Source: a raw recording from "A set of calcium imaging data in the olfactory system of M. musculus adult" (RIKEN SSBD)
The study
In vivo two-photon GCaMP imaging of the adult mouse olfactory system (sensory neurons, their axon terminals in glomeruli, and mitral/tufted cells), comparing activity during nasal airflow (natural breathing, artificial sniffing or continuous flow) and during odors at several dilutions.

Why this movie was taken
It is one of many recordings, not chosen for what it shows and possibly uneventful. It films olfactory bulb mitral/tufted cells (glomerular dendrites, inferred) with amyl acetate 1:100000 and continuous airflow in place of sniff pulses; odor and airflow are inferred from file labels. A companion recording uses periodic airflow. GCaMP variant and mouse line are not given. Both panels show the same 509 x 24 µm strip (0.66 µm per pixel, enlarged 3x). Top: fluorescence in gray, lightly smoothed. Bottom: dF/F against the 41-46 s mean, blurred 4 µm: black no change; red +30%, yellow +80%, white +150% or more; blue -25%, cyan -50%. There are 188 frames, 0.106 s apart, each the mean of 3 scans, covering 41.0-60.8 s of a 315 s recording. Stimulus times were not recorded; the first of six odor presentations is inferred at about 48 s from other sampled trials. No motion or bleaching correction; detector offset not subtracted.

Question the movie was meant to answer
Does fluorescence along this strip change around the inferred odor time under continuous airflow, and if so where and when?

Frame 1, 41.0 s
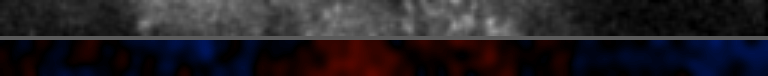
Mitral and tufted cells, the bulb's output neurons, each send an apical dendrite into a glomerulus, where it branches into a tuft. There, axons of sensory neurons sharing one odorant receptor release glutamate onto it, while periglomerular and short-axon cells, driven by the same input, restrain both sides of the synapse. Depolarized tufts admit calcium through voltage-gated channels and NMDA receptors, and GCaMP reports that calcium. Sniffing normally delivers odor in pulses and also paces these cells, partly because many sensory neurons respond to airflow itself. Here, steady airflow should remove the sniff pulses, although the odor itself may still be delivered in pulses. The test is whether dilute amyl acetate can recruit particular glomeruli without sniffing, and whether their response lasts or fades.

The network is now in its pre-odor state, about 7 s before the inferred onset. GCaMP signal is strongest in a mottled stretch of roughly 250 µm, probably the neuropil of a few neighboring glomeruli, whose borders are not clear; the dim ends probably hold fewer labeled dendrites or lie out of focus. One patch about 60 µm wide within the bright stretch sits about 6% above its own baseline mean, while the neuropil on one side is slightly below and on the other slightly above. This could be ongoing tuft activity driven by airflow or local circuits, but a single frame cannot exclude noise or slight tissue movement.

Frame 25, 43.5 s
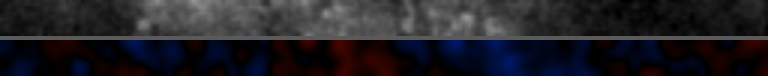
The bulb's output network remains in its pre-odor state, with no sustained recruitment anywhere along the strip. The patch raised at 41.0 s fell back within about 0.2 s, rose weakly again at 41.4-41.5 s, dipped about 5% below baseline at 43.0-43.2 s and is weakly above it now, so it was a passing fluctuation.

Other stretches also rise and fall by about 3-6%. Some involve 60-85 µm of tissue together, and the clearest, at 41.8 s, filled one bright neuropil patch nearly to its edges. That scale and fit to anatomy are hard to get from pixel noise alone, and the bright puncta barely shift, which argues against lateral movement but not small focus changes. Possibly the tufts within a glomerulus fluctuate together: in other work, gap junctions, shared glutamate and bursting external tufted cells synchronize sister cells. Neighboring patches mostly rise at different moments, although the two at the punctate end rose together at 41.4-41.5 s, so some drive may be shared. No regular rhythm is evident. This variability is the background that an odor response must exceed or outlast.

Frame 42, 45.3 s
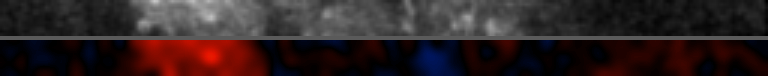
A dendritic field about 85-90 µm across, the size of a single glomerulus, has just become active as a unit. Its GCaMP signal sat slightly below baseline until 44.4 s, edged above it by 44.7-45.0 s, then jumped within about 0.2 s to some 15% above baseline on average, 10-20% over most of the field. Because the detector offset is included in the baseline, the true fractional change is larger. The rise fills the patch and stops at its dim borders, while the neighboring neuropil stays near baseline with its puncta in place. A shift in focus is therefore an unlikely cause, and the patch is probably one glomerulus; mouse glomeruli have a median effective diameter near 78 µm (PMC12686850).

Tufts of sister mitral and tufted cells have probably depolarized together, through an external tufted cell burst or a volley from airflow-sensitive sensory axons. A hotter spot about 10 µm wide, reaching about 35%, may be a thick dendrite or a juxtaglomerular cell body. The rise precedes the inferred odor onset by nearly 3 s, so it is probably spontaneous, unless that timing is wrong.

At 43.9 s, a weaker rise of about 5-7% spanned about 140 µm of the other bright neuropil, then vanished by 44.2 s, so neighboring patches can sometimes rise together.

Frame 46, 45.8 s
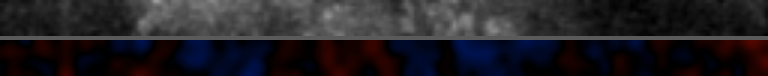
The active glomerulus-sized field has switched off: its GCaMP signal roughly halved within about 0.1 s, left a weak, uneven remainder at 45.6-45.7 s, and is now at or slightly below baseline. Calcium entry into the tufts has therefore probably stopped, leaving pumps, exchangers and buffers to clear what remained. A short shared burst fits this better than sustained drive, and feedback inhibition from periglomerular cells may have helped end it. The indicator smooths the underlying spikes, so the burst itself was probably shorter than the transient. The present dip need not mean inhibition, because the reference mean includes the burst.

Neighboring neuropil shows only small, changing fluctuations and does not take up the activity. Its puncta stay in place, although a brief focus change cannot be fully excluded. The hot spot faded with the first drop, so its identity as a dendrite or cell body is doubtful. This brief, self-ending event makes persistence a useful test for any later odor response.

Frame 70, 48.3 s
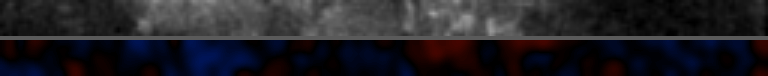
Neighboring glomerular fields are taking turns at brief activity, and no lasting odor response has appeared by 48.3 s, just after the inferred onset. At 46.5-46.6 s, GCaMP rose by about 8% across the punctate neuropil, while the field that burst at 45.3 s lay about as far below baseline. At 46.8 s the patch between them rose on its own by about 11%. By 47.0 s, the burst field was itself up by about 8%, roughly half its first burst, over the same territory, and by 47.5 s it had switched off again. Its tufts therefore fire repeated short bursts, about 1.7 s apart here. Activity appeared in three neighboring fields in turn within about 0.4 s. This could be separate local drivers, probably external tufted cells, firing by chance in that order, or weak coupling between glomeruli; lateral inhibition could contribute, but one sequence cannot show it.

The burst field then stays below baseline from 47.5 to 48.3 s, deepest, by about 9%, at 47.7-47.9 s, when its neighbors are not dimmed. One earlier burst would inflate the reference by only a few percent, so inhibition or reduced tonic drive is plausible, though a local focus change remains possible. The punctate neuropil and its neighboring patch rose together by about 4-5% at 48.0-48.1 s. That rise, and the faint remainder in the punctate neuropil now, are within pre-odor variability.

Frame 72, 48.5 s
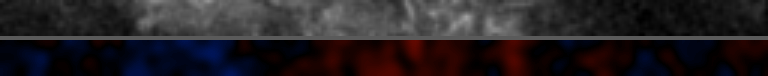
The two neuropil patches beyond the burst field are now modestly active together. The punctate neuropil was already slightly raised at 48.3 s, and it stayed patchily so at 48.4 s. The patch between it and the burst field was still below baseline at 48.4 s, then rose above it within about 0.1 s, so a weak GCaMP elevation now spans roughly 160 µm, with gaps. Tufts of more than one glomerulus have probably gained calcium almost together, which fits a shared sensory volley better than a single external tufted cell burst.

Amyl acetate could be that drive, given the inferred onset at 48 s. However, the jump rests on one frame and resembles the brief joint rise at 43.9 s, so only persistence would favor odor. The burst field stays below baseline, about 1 s after its burst ended. Lateral inhibition from its active neighbors is possible, but its dip began before their joint rise. These opposite signs exclude a uniform brightness change, though not a slight focal tilt.

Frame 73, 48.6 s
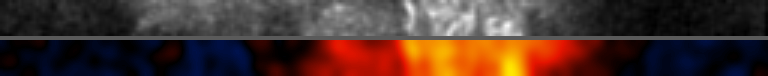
The tufts in the punctate neuropil have abruptly joined in strong activity, probably the first odor response. Within about 0.1 s their GCaMP signal climbed from near baseline to roughly 45-65% above it, up to 75% in places, well beyond the 15% or less of the earlier bursts. Gaps between the puncta brighten too and the puncta stay in place, so calcium has probably risen throughout a glomerulus's dendrites rather than the tissue having moved. The weak joint rise at 48.5 s now looks like the foot of this response.

The patch toward the burst field rises less, by about 20%, with a sharp step at the border, as expected if a second glomerulus receives weaker drive from its own receptor type. The glow spreading into dim tissue on the far side could be out-of-focus light. The burst field stays slightly below baseline, so recruitment is selective. Amyl acetate fits the inferred timing, and steady airflow evidently does not prevent a fast onset; persistence remains untested.

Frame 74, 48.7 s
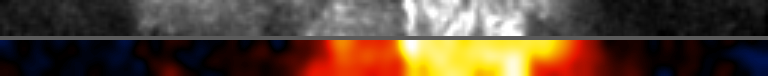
The tufts of the punctate neuropil are still being driven: over this further 0.1 s their GCaMP signal climbed from about 45-80% to roughly 80-120% above baseline, higher at a few spots, and now fills a patch about 80 µm wide. Calcium entry therefore still outpaces clearance, which fits continuing sensory glutamate release, probably amplified by external tufted cells and glutamate shared among sister dendrites. GCaMP's own rise time could account for part of the climb.

The adjacent patch rises in parallel to about 40-50%, and the step between them stays sharp. Two glomeruli receiving the same odor at different strengths would behave this way, whereas activity spreading from one to the other should blur that border. The dim fringe on the far side brightens too, grading away smoothly, as scattered or out-of-focus light would, though sparse dendrites there may contribute.

The burst field has returned to baseline or just above while its neighbors strengthened, which weakens the earlier suggestion that they were inhibiting it.

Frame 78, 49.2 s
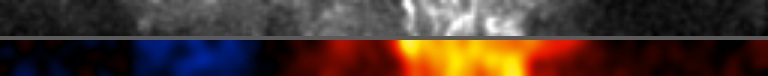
The responding glomerulus has passed its peak: its tufts held about 80-140% above baseline until 48.9 s, then fell to roughly 50-75% by 49.2 s. Calcium clearance now exceeds entry, so drive has probably weakened, through feedback inhibition, receptor adaptation, the end of a burst or a gap in odor delivery. GCaMP's slow decay hides how abruptly firing fell.

The adjacent patch peaked with it but has collapsed from about 40-45% to 10-15%, losing a larger share of its signal. Light spilling over from the stronger glomerulus would fade in proportion, so this patch probably has its own, briefer activity, although GCaMP's nonlinearity could exaggerate the difference.

The burst field hovered near baseline until 48.9 s, then dipped by about 8% across its whole territory, stopping at its borders. Delayed lateral inhibition through short-axon cells is possible again, but this field dipped similarly before the response, so its own cycle of activity may explain it. Puncta stay in place; a slight focal tilt remains possible.

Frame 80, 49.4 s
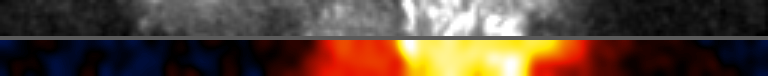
The responding glomerulus has been driven again: its tufts rebounded from roughly 50-75% above baseline to an average near 85% at 49.3 s and 110% by 49.4 s, almost matching the first peak. The fall at 49.2 s was therefore a trough, and lasting receptor adaptation is an unlikely cause of it.

The adjacent patch recovers too, from 10-15% to about 35-40%, with most of its climb in the last 0.1 s. Paired troughs and rebounds suggest shared pulsed drive, while the still-sharp step between them fits two separately wired glomeruli. The simplest source would be outside the bulb: odor delivered in pulses, or residual breathing. External tufted cells, which burst rhythmically in slices (PMC5776129), could also re-excite their tufts on top of steady odor input, with inhibition closing each burst, but separate glomeruli would then need a shared timer. Two peaks cannot establish a rhythm.

The burst field returns almost to baseline as its neighbors strengthen, as it did at 48.7 s, which argues against immediate inhibition from them. The response has now lasted about 0.8 s, longer than the pre-odor bursts.

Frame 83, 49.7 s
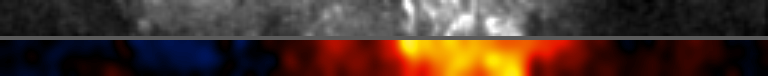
The responding glomerulus has ended a second wave of activity. Its tufts averaged about 110% above baseline until 49.5 s, eased by 49.6 s, then fell within 0.1 s to roughly 45-70%. The adjacent patch crested with it near 40% and dropped to about 10-15%. Paired crests about 0.6 s apart now strengthen the case for shared pulsed excitation. Pulsed odor delivery or residual breathing would time both patches at once; external tufted bursts closed by periglomerular inhibition remain possible. The first glomerulus remains well above baseline, so calcium from the earlier drive has not cleared or some input persists.

The burst field sits about 4% low, half the depth of its 49.2 s dip, and does not change through the steepest fall in its neighbors, so a brightness or focus change shared by the whole strip does not explain that fall. As in the first trough, the adjacent patch lost about two thirds of its elevation while the stronger glomerulus lost under half, which fits briefer activity of its own better than spillover of light.

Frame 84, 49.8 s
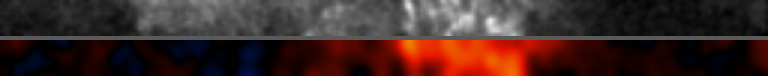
The responding glomerulus is still switching off: its tufts fell within about 0.1 s from an average near 60% above baseline to about 35%, already below the trough at 49.2 s. Losing about 40% of the elevation this fast suggests that calcium entry has dropped sharply and that pumps and exchangers, filtered by GCaMP's decay, now set the pace. Its signal nevertheless remains the strongest on the strip, so another wave is still possible. The dim fringe on the far side fades alongside, consistent with scattered or out-of-focus light.

The adjacent patch slips to about 5-10%, while the burst field drifts from about 4% below baseline to near it. A shared focus shift would not move the fields in opposite directions. Release from lateral inhibition could explain the recovery, but it is hardly larger than frame-to-frame variation, and this field also recovered at 49.4 s while its neighbors strengthened.

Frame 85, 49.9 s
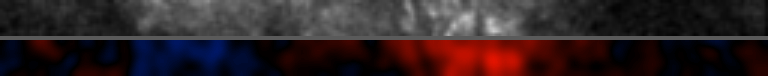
The responding glomerulus keeps shutting down, but unevenly. The tufts on its side toward the adjacent patch fell within about 0.1 s from roughly 25-35% above baseline to about 10%, while those on the far side still hold about 20%. The sharp step at the shared border has therefore softened. Sister tufts probably clear calcium at different rates, or some still receive drive or escape local inhibition. Losing over half the elevation this fast is quick for most GCaMPs, so noise or a slight focus change may exaggerate the loss at the border.

The adjacent patch is within a few percent of baseline, so no third wave is visible yet.

The burst field is again about 5% low across most of its territory. Its recovery at 49.8 s thus lasted only about one frame, which weakens both release from inhibition and a slow intrinsic cycle as explanations; focus flicker or noise riding on a mild depression is now more plausible.

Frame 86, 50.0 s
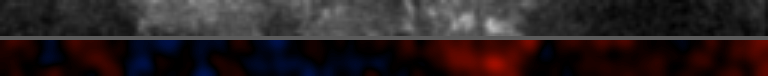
The responding glomerulus is now nearly silent: its tufts fell again within about 0.1 s, from about 16% above baseline on average to about 7%, with the most persistent signal, near 12%, in a few dendrites toward the far edge. Calcium clearance is no longer being offset by much new entry. The adjacent patch has returned to baseline or just below, so its drive has probably stopped too.

The first two crests were about 0.6 s apart, so a regular pacemaker or residual breathing should have brought a third by about now, yet both patches are still falling. The response therefore looks like two pulses within about 1.4 s rather than a sustained rhythm. A short odor presentation delivered as two pulses would look like this; alternatively, inhibition or adaptation now holds the tufts down. Without stimulus times these cannot be separated.

The burst field is back close to baseline, with only scattered dips. Such frame-to-frame reversals support flicker over odor-evoked lateral inhibition.

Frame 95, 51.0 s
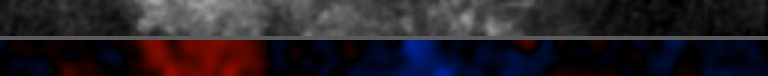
The burst field has fired again, for the first time in about 4 s, while the odor-responding glomerulus has gone quiet. Its GCaMP signal fell to about 7% below baseline at 50.5 s, neared baseline by 50.7 s and is now up by about 11% on average, stopping at its own borders. Its tufts have probably burst together as before, so they kept their drive but stayed silent through the neighbor's response. Odor-evoked lateral inhibition could have held them off, though two earlier bursts set no reliable interval.

The responding glomerulus reached baseline by 50.1 s, rose by only about 8% at 50.5 s without the adjacent patch, and is now about 5% below baseline, most clearly near their shared border. That weak rise coincided with the burst field's dip and preceded its burst by about 0.4 s, as at 46.6-47.0 s, although the adjacent patch did not take part this time. Rebound from lateral inhibition is therefore worth reconsidering, and the 50.0 s flicker explanation does not fit this field-filling dip, which lasted about three frames, well.

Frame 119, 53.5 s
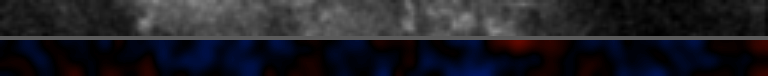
The burst field has fired once more and shut off again, while the odor-responding glomerulus stays quiet, so the odor response looks transient rather than sustained, although whether odor is still arriving is unknown. After its 51.0 s burst, the burst field's GCaMP swung to about 9% below baseline by 51.4 s, across its whole territory. It was near baseline at 51.8 s, dipped as deeply at 52.2 s, then jumped within 0.2 s to about 11% above baseline at 52.4 s, as strongly as at 51.0 s and within the same borders. It was back near baseline by 52.7 s, rose weakly for one frame at 53.2 s and is slightly low now. The interval of about 1.5 s resembles the 1.7 s between its first two bursts, so its local drive has resumed.

Dips precede this field's bursts as well as follow them. The 52.2 s dip came while its neighbors were also slightly below baseline, so no visible neighbor activity is needed to produce a dip and burst. That weakens lateral inhibition and rebound as the cause; periglomerular feedback, afterhyperpolarization or an intrinsic cycle in external tufted cells fits as well.

The responding glomerulus showed only a 4% rise at 51.2-51.3 s. A small spot at its far edge stays slightly raised for much of the interval. A few dendrites may retain calcium, but its place at the strip's margin makes slight drift equally plausible.

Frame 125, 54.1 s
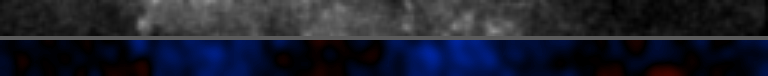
The strip's output dendrites stay quiet: over this 0.6 s no field bursts, and the odor-responding glomerulus shows no new wave. Its tufts hovered slightly below baseline until 53.9 s, then slipped over the last two frames to about 6-9% below. The burst field is similarly low, as it was at 53.6-53.7 s before partly recovering. The patch between them is close to baseline now, so neither a uniform brightness loss nor bleaching alone explains the pattern.

With both fields low and no neighbor visibly active, lateral inhibition driven by a bursting glomerulus is not needed here. Reduced tonic drive or lingering local inhibition after the response could lower resting calcium, but a dip this small and brief may also be noise or a focus change.

The raised spot at the responding glomerulus's far edge lasted until 53.9 s and has now faded. Slow calcium clearance from a few dendrites is possible, but its loss at the strip's margin also fits slight drift.

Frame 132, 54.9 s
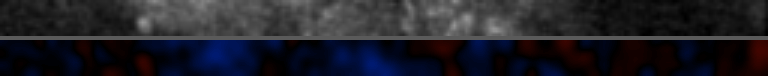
The strip's output dendrites remain quiet, with no burst and no new odor wave over this 0.7 s. The odor-responding glomerulus is drifting back toward its resting calcium: its tufts stayed about 4-8% below baseline through 54.8 s, then neared baseline, with patchy, slight elevations now. Those rest on one frame, so they do not yet show renewed drive. The depression lasted over half a second, so I was too quick to call it brief at 54.1 s; reduced tonic input, lingering inhibition or slow focus drift now fit better than noise.

The burst field neared baseline at 54.3-54.5 s but is again about 4% low, and the patch between the two fields has slipped from near baseline at 54.6 s to about 5% below.

The burst field last fired at 52.4 s, about 2.4 s ago. Its bursts have come singly or in pairs about 1.5-1.7 s apart with longer gaps between, so a pause of this length is not unusual and says little about lasting suppression after the odor.

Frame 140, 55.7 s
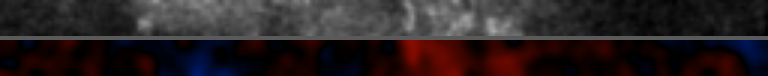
The tufts of the odor-responding glomerulus are becoming weakly active together again. They fell to about 8% below baseline at 55.2 s, recovered patchily through 55.4-55.6 s, and now sit about 8% above it over most of their territory. The rise stops sharply at the border with the adjacent patch, which stays near baseline, and the puncta hold their places, so a glomerulus-wide calcium gain is more likely than tissue movement.

This is less than a tenth of the odor response's peak and lacks its partner patch, so it resembles this glomerulus's pre-odor rise at 46.6 s in size. A small external tufted cell burst or weak sensory input is probable; one strong frame cannot exclude the foot of a larger wave. The renewed dip and rapid rise also make slow focus drift or uninterrupted inhibition less convincing than I proposed at 54.9 s.

The burst field has recovered unevenly from a mild depression to near baseline.

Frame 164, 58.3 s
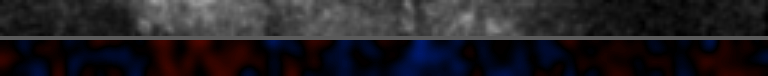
The odor-responding glomerulus did not build a new wave: its 55.7 s rise had gone by 55.9 s, so it was a brief, weak event rather than the foot of a larger response. A response like the first would have been unmistakable here. Its tufts then fell to about 8% below baseline at 56.6 s and stayed mostly 2-4% low afterward, consistent with reduced tonic drive or lingering inhibition, or with slow bleaching or focus drift.

The burst field has become weakly active again in a series of small rises: about 4% at 56.1-56.2 s, 4% at 57.0 s, 6% at 57.6 s and 3% now, with lows between. The last few come about 0.6 s apart. They are less than half the size of its full bursts, and may be small external tufted bursts or input paced by residual breathing, though events this weak cannot establish a rhythm. The 56.1 s rise followed its neighbor's by about 0.4 s, as at 46.6-47.0 s and 50.5-51.0 s. However, the later rises had no such leader, all three fields were low at 56.6 s, and the adjacent patch rose alongside at 57.0 s, so shared drive or focus changes compete with lateral inhibition and rebound.

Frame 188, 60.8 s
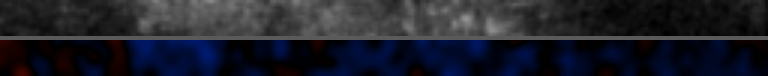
The burst field has fired again and shut off, while the odor-responding glomerulus stays quiet. After a low at 58.5 s it rose by about 7% at 58.8 s, a field-filling event about two thirds the size of its 51.0 s burst. It was about 5% below baseline at 59.1 s, near it at 59.5 s and low again at 60.0 s, then stood about 11% above, up to 27% at a hot spot, at 60.3-60.4 s, stopping at the field's borders. Now it is about 5% low. Dips also followed several of its earlier bursts, so feedback inhibition or afterhyperpolarization is plausible. Bursts comparable to the pre-odor ones argue against bleaching or focus loss having silenced this field.

At 60.0-60.1 s the adjacent patch rose by about 7% while the responding glomerulus did not, which strengthens its case as a separate glomerulus rather than spillover. It led the burst field by 0.2-0.3 s, as it did at 46.8-47.0 s, so weak coupling between the two is possible. However, the 58.8 s rise had no such leader, so rebound from lateral inhibition remains unproven.

Overall, continuous airflow allowed one selective, two-pulse response, probably to odor, lasting about 1.4 s. Whether it repeats across presentations would test that link.

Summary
Mitral and tufted cells collect receptor-specific input through dendritic tufts in glomeruli, where sensory axons excite them and local interneurons restrain them. GCaMP reports the resulting calcium. Before the inferred odor, a field about 90 µm wide, probably one glomerulus, fired brief bursts averaging about 15% at 45.3 s and 8% at 47.0 s. Its neighbors mostly fluctuated separately. All percentages include the detector offset, so true changes are larger.

At 48.6 s, the tufts of the punctate neuropil abruptly gained calcium, averaging nearly 120% above baseline at 48.8 s. They fell to about 65% at 49.2 s, rebounded to 110% at 49.4-49.5 s, then reached near baseline by 50.0-50.1 s. The adjacent patch followed more weakly, peaking near 40%, with a sharp step at the border. The burst field stayed near or below baseline.

Afterward the burst field fired again at 51.0, 52.4 and 60.3 s, and more weakly at 58.8 s, while the responding glomerulus showed only weak rises, about 8% at 50.5 and 55.7 s. External tufted cells probably help synchronize each field, and inhibition may end its activity, but neither was imaged separately.

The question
Partly answered. Fluorescence clearly changes near the inferred odor time: strongly in a patch about 80 µm wide from 48.6 to about 50.0 s, weakly in its neighbor, and not upward in the burst field. The 48.5 s frame shows the possible foot of the response, 48.7 and 49.4 s the two waves near their crests, 49.7 s the second decline, and 53.5 s the quiet afterward. The size and duration exceed every pre-odor event, and in-place puncta argue against lateral movement. The companion recording of this strip under periodic airflow responds at the same time, in the same patch, which strengthens the link to odor. There the adjacent patch reaches about 110% and the burst field about 20%, so recruitment is narrower under continuous airflow in this one pair of trials. Attribution to amyl acetate remains probable only: stimulus times are inferred, and there is no blank. Without the odor's end time, the fading cannot be assigned to adaptation, inhibition or odor removal.

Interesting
1. Two pulses under steady airflow. Crests about 0.6 s apart are shared by both responding patches and fall within about 0.1 s of the crests in the periodic-airflow companion. There, the same glomerulus follows a 0.6 s rhythm before odor; here it shows no clear 0.6 s rhythm. Odor delivered in externally timed pulses is therefore the leading explanation, ahead of residual breathing or rhythm made within the bulb. Record odor concentration and respiration at the nose, and test whether the pulses lock to either.

2. Glomerulus-wide bursts without odor. The burst field fired as a unit before the response and repeatedly after it, with dips before or after many bursts. Coordinated tuft activity is fairly likely; its source and the inhibitory meaning of the dips are unclear. In rats, most spontaneous bulb firing survives block of the olfactory nerve (PMC3166066), so a local source is plausible. Stop the airflow or silence sensory input, and record external tufted cells alongside.

3. A quiet burst field during the response. No burst was seen there from 47.5 until 51.0 s, which could mean lateral inhibition. Confidence is low, because its dip began before the response, a similar silence followed the 52.4 s burst, and the field was excited during odor in the companion recording. Align burst times to many odor and blank trials, and silence short-axon cells.

